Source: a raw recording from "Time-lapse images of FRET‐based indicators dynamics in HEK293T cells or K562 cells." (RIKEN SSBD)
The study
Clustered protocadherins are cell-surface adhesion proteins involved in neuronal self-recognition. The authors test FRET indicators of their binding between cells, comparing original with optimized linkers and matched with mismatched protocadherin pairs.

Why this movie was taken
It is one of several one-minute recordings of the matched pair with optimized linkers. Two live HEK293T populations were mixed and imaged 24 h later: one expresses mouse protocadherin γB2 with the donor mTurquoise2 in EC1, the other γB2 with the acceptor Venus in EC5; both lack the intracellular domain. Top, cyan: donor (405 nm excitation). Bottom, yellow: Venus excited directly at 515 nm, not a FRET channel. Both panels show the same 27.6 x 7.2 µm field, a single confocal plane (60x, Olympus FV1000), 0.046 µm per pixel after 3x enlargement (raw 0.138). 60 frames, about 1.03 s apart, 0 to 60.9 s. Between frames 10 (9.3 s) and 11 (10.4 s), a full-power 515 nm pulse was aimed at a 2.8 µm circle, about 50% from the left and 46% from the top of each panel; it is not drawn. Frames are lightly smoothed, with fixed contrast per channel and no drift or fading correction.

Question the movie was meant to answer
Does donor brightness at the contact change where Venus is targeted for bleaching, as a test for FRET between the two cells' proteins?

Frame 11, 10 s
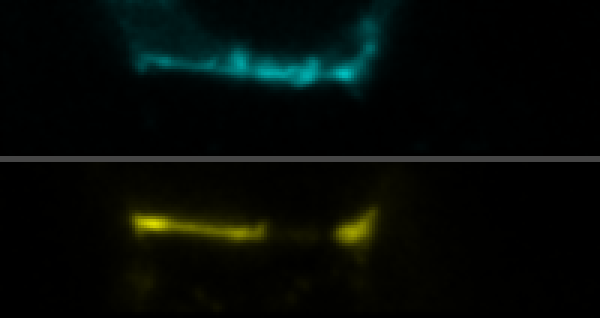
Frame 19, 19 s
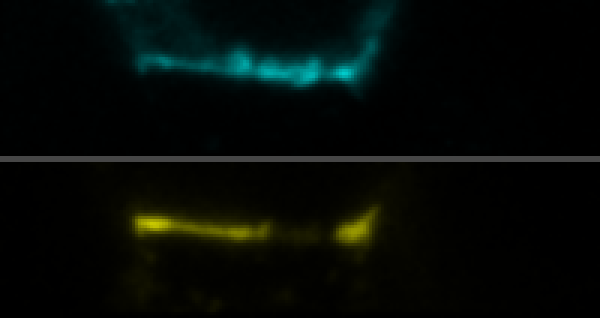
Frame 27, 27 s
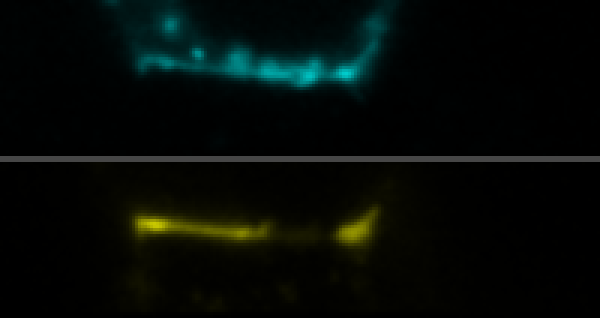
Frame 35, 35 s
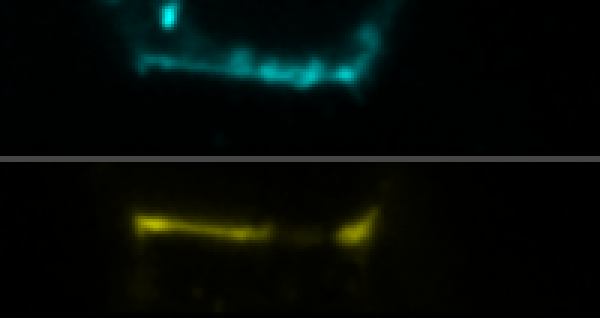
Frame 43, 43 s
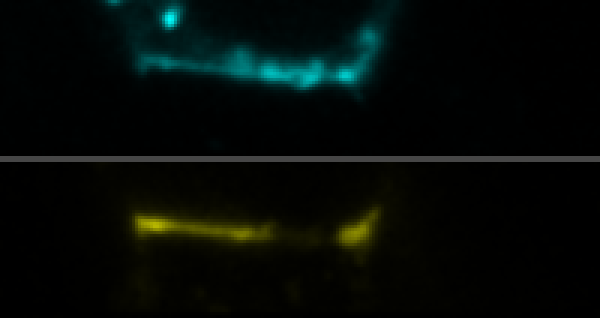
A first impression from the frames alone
Tailless γB2 barely exchanges: the gap keeps defined edges for 50 s. The bleached stretch stays a trace and both flanks end at defined edges to the last frame, although the protein has no intracellular domain to anchor it. A freely diffusing membrane protein would be expected to blur a 3 µm gap in this time. Trans binding plus cis contacts in a lattice could explain it. Other explanations are crowding, a membrane barrier, or a depleted pool of free Venus-γB2 around the contact. The gap reports on the Venus cell only; donor exchange is not tested.

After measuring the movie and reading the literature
Bleached gap at protocadherin contacts barely refills
In six of six recordings of cells joined by protocadherin γB2 lacking its intracellular part, a bleached stretch about 3.6 µm wide (3.5 to 3.7) regained only about 1 to 9% of the lost signal in 50 seconds; why the protein is so still was not tested.

Protocadherin γB2 joins two cells through its outer domains. Here the intracellular part is removed, so it has no tail to link it to the cytoskeleton. A laser pulse meant as a FRET test bleached Venus-γB2 in a short stretch of contact, which makes each recording a short recovery experiment.

What would name a cause is missing: no bleach on free membrane, no binding mutant, no unrelated protein, no full-length γB2. So the slowness is measured and its mechanism is inferred.

The observation holds. In the main movie the gap is 3.60 µm wide after the pulse and 3.55 µm at the end. The core rises from 9.0% to 10.1% of its flanks, about 1% of what was lost. Simulated diffusion shows the test would have seen movement: D=0.01 µm²/s would double the core signal and 0.124 would nearly erase the gap.

It repeats: 6 of 6 movies, original and optimised linkers, keep a dark gap and regain 1-9%. They are not identical, and not frozen. Eight of 11 edges broaden slightly. Post 190220_02 narrows from 3.68 to 3.33 µm and regains 8.7%; Post 190214_09 blurs at one edge, near the field border. Edge widths, whole profiles and core level disagree on D by severalfold; together they give roughly 0.001-0.01. Smoothing, fading and drift affect these numbers but cannot make the gap stay.

What slows the protein? A barrier would have to coincide with laser-set borders on every contact. Scarcity of free protein is not enough, because the flanks are loaded with Venus that itself hardly moves in. That leaves binding by the ectodomain (inferred, about 65%). Trans binding is present, since the donor brightens in the same stretch. Whether cis contacts complete a lattice is untested; crowding, Venus self-association and damage from the pulse remain open.

The nearest paper I opened shows γB4 without its intracellular domain in an ordered zigzag array between cells, unlike the full-length protein (PMC11830823). This makes a still, tailless γB2 less surprising than the first reader thought. LI-cadherin in HEK293 contacts diffuses at 0.124 µm²/s (PMC3478510) and tailless E-cadherin is only about 30% immobile (PMC4728362), so slowness is not automatic.

The source plots Venus after bleaching (Fig. 2d caption), so missing recovery is probably visible there, though passages I read do not discuss mobility. I found no published FRAP of a clustered protocadherin in a limited search. What may be new is a mobility estimate for γB2 in six contacts.

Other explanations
1) Trans binding plus crowding, no ordered lattice: fits everything measured; about 30%. Only cis mutants would separate it.
2) Depleted free pool: free membrane reads about 10-30% of the contact peak in 5 movies (rough, no background subtraction), so free exchange alone would return little. It still needs the resident flank protein to be slow, so it is a contributor, not a substitute.
3) Membrane barrier at the gap borders: would have to coincide with both laser edges each time; very unlikely. Fine corrals slowing everything: about 8%; a non-binding E-cadherin mutant is 31% immobile at junctions (PMC4728362).
4) Damage or cross-linking by the full-power pulse: about 12%, not excluded. Persisting patterns in unbleached flanks argue against it as the only cause, weakly.
5) Venus self-association in EC5 or overexpression packing: about 10%, not tested.
6) Fading, drift, smoothing or clipping creating the stillness: rejected by flank normalisation, registration and simulated diffusion. They do limit the accuracy of D.

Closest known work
NEAREST: PMC11830823 (passages opened): γB4 lacking the intracellular domain makes an ordered zigzag array at HEK293T contacts, full-length does not. Same family and truncation; it is EM, with no mobility measurement in the passages found. Left as new: live-cell slow refilling of another isoform, γB2, in six contacts; not the lattice.
PMC8593154 (passages opened): the source; same constructs, Venus trace plotted, mobility not discussed in passages read.
PMC3478510 (passages opened): LI-cadherin in HEK293 contacts redistributes in minutes, D=0.124 in contacts and 0.42 µm²/s outside. Opposite result, different cadherin. It quotes E-cadherin plaques as up to 90% immobile or D=0.0007, so slow cadherins at contacts are known.
PMC4728362 (passages opened): tailless E-cadherin about 30% immobile; contrast.
PMC8901172 (passages opened): cis/trans zipper model; no cell FRAP in passages read.
PMC3601302, PMC10544333, PMC4660814 (opened by keyword): no FRAP of clustered protocadherins found.
PMC3847041 (opened by keyword): no match for FRAP terms.

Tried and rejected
Two-edge fits became unstable late in Post 190214_09 and Pre 190214_09, so one-edge bootstrap fits were added; some frames of Post 190214_09 stayed misregistered. Raw core intensity looks flat because fading and refilling may oppose each other, so flank normalisation was used. My first summary of D as at most about 0.002 in most contacts rested on edge widths alone; whole-profile and core readouts give up to about 0.01, so it was widened. Donor brightening cannot test donor exchange, since its position is set by bleached Venus. Free membrane was never bleached. A further search was refused for quota; the literature search covers open-access papers only.

